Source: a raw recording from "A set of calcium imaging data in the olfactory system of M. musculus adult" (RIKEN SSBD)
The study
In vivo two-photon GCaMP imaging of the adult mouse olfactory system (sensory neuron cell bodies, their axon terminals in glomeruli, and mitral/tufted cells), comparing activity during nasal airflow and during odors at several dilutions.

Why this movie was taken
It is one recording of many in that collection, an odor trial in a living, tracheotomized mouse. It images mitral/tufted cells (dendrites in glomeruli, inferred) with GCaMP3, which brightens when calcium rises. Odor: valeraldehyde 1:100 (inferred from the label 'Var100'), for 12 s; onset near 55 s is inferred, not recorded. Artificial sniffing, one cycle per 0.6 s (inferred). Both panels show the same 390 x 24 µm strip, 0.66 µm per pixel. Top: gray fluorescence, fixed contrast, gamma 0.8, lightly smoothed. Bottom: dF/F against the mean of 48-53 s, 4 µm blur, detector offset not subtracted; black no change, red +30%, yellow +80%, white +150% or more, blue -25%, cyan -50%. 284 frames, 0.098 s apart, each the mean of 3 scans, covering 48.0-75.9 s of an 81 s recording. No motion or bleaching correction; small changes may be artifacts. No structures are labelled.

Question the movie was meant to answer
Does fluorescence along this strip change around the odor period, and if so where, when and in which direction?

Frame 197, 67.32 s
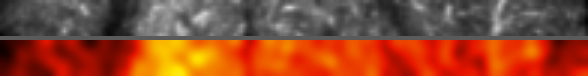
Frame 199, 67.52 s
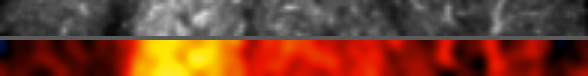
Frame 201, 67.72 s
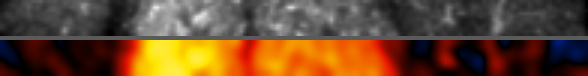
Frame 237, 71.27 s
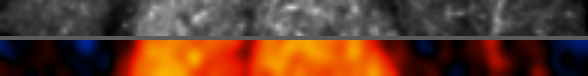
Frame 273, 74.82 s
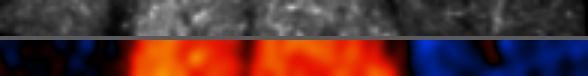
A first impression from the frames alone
Odor offset moves the third territory to nearly the opposite sniff phase, with pulses far larger than before odor. Seen: during odor the third crests just ahead of the fourth. After about 67.5 s it turns upward about 1.0 s after its last rise began, then pulses every 0.6 s nearly opposite to the fourth, swinging about 25-30 percentage points against a 1-2% ripple before odor. Indicator decay cannot produce new rises or a new phase. Known: airflow and odor can drive bulb outputs at different sniff phases. Inference: two inputs may reach these tufts at different phases, and the odor leaves the airflow-phase input strongly amplified. Another possibility is that valeraldehyde absorbed in the nasal mucus desorbs between air pulses. Clean air would then dilute it during each pulse, so residual odor would peak at the opposite phase from delivered odor.

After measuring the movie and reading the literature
After odor, one bulb patch pulses against its neighbor
In four of four recordings from one mouse bulb strip, when a 12-second odor ended one patch stayed bright and pulsed out of step with its neighbor; in three of the four it was already weakly out of step before the odor, and the cause is untested.

No clean-air trial, pump trace, odor trace or sensory-terminal movie was available, so the cause below is inference.

Four patches in a strip of mouse olfactory bulb, probably glomeruli, were followed. The first reader saw the third switch to nearly the opposite sniff phase from the fourth when odor ended. This is seen in 4 of 4 movies of one field, one odor, one dilution. In the main movie the third leads the fourth by 0.11-0.17 cycle during odor and sits 0.43-0.45 cycle away afterward, with a 53% swing, while the fourth keeps its timing. The switch comes at about 67.5 s.

Could processing make it? The display averages three scans, smooths and blurs, and excerpts 28 s. Either half of the frames gives the same phase (+0.38 to +0.48), and gaps A and C beside the patches show little of it. Motion, saturation and duplicate frames do not explain it.

The reading needs correction. Before odor the third patch already pulsed opposite to the fourth in 3 of 4 movies, at 7-18%, surviving subtraction of the gaps. So odor offset mostly restores a weak earlier phase, 2.3-7.5 times larger. In trial 1 the weak pre-odor ripple was in phase, but much of it may be spilled light: subtracting gaps leaves +0.27 to +0.87 of +1.36 raw units. By file number, the opposite phase before odor appears only after trial 1. That hints at carry-over, with order and spacing unrecorded.

After odor the second and third patches stay far above baseline; the other two do not. The third bottoms when the fourth crests. My preferred account, about 60%, is a lasting drive lowered by each clean-air pulse: residual odor diluted in the nose, the reader's second idea, or after-discharge cut by inhibition. Against it, across 12 cycles per movie the swing does not follow the raised level (r -0.41 to +0.49), and in the main movie it does not decay over 8 s. A separate airflow input amplified by odor keeps about 25%. Direct inhibition from the fourth is unlikely, since swings do not rise together (r -0.11 to -0.69).

The nearest paper opened, PMC6597857, reports suppression by clean-air inhalation and proposes removal of nasal odor components; PMC13066794 reports lasting inverted post-odor states. What is left is a sniff-phase switch at odor offset in one patch, not seen in passages read. Iwata et al. 2017, the likely source, could not be read and may plot it. Terminal imaging and a clean-air switch would decide between nose and bulb.

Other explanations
1. An airflow-phase input belonging to T3, amplified by odor (reader's first reading): about 25%. For: antiphase before odor in 3 of 4; steady post swing. Against: no antiphase in trial 1. Because trial 1 contains in-phase spill, this count weakens but does not exclude it.

2. Direct inhibition by T4's glomerulus: about 5%. For: troughs at T4's crest. Against: T3's swing is not larger when T4's is larger (r -0.11, -0.54, -0.69, -0.26); in trial 1 T4's swing falls 3.5 to 1.0 while T3's stays 6.2-6.9. The negative r could come from in-phase spill of T4 light into T3.

3. Delayed excitation at low residual concentration: about 8%. The T3 peak moves from 125-161 to 509-535 ms after T4's trough. Lower concentration or adaptation can delay bulb responses; a delay this large was not found in what I read.

4. Motion, saturation, splice, frame averaging, neuropil spill, pump jump or indicator decay as the cause of the post-odor antiphase: under 2%. Gaps beside T3 show little of it (gaps A, C: -0.86 to +0.11 raw against -4.35 to -8.84 in T3).

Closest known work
NEAREST, opened in passages: PMC6597857, artificial inhalation with two-photon imaging. Same: clean-air inhalation suppresses some tufted and mitral cells and some sensory inputs; suppression is easier to see on raised ongoing activity; the authors propose that clean air transiently removes nasal odor components; small post-odor transients are put down to incomplete clearance. Differs: 0.25 Hz, not 1.66 Hz. LEFT AS NEW: one glomerular patch going from in-phase odor pulses to large antiphase pulses at odor offset, 4 of 4 trials in one field.

PMC13066794 (opened, passages): mouse mitral/tufted glomeruli show lasting OFF states anticorrelated with ON. Differs: sniff phase not analyzed in passages read; T3 is active both ON and OFF.

PMC3761593 (Patterson 2013, odor afterimage): not in the open collection; known by title only.

PMC7378796 (opened, passages): mitral and tufted cells prefer different sniff phases. PMC4672005 (opened, passages): adapted responses resemble weaker odor. PMC8059884 (opened, passages): glutamate signals that return slowly after odor. PMC5719977, PMC6397952, PMC5179112, PMC3610170, PMC12236928 (opened, passages): history, concentration change, respiratory gating, sniff dynamics, latency. An offset switch of sniff phase was not seen in any passage read.

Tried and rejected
Motion, saturation, duplicate frames, pump jump, indicator decay, off-frequency noise and sparse sampling were tested and do not produce the post-odor antiphase. Withdrawn from the first version: that T3 truly pulsed with airflow before trial 1; gap subtraction shows much of that may be spill. Prediction that came out against the preferred reading: T3's swing does not track its raised level. Inhibition scaling with T4 also failed. A check crashed and was rerun as a check, whose micrometer scale is approximate; a threefold error still leaves cyclic shift under 0.2 um. The movies are excerpts (48-75.9 s), so recovery to baseline is not seen.

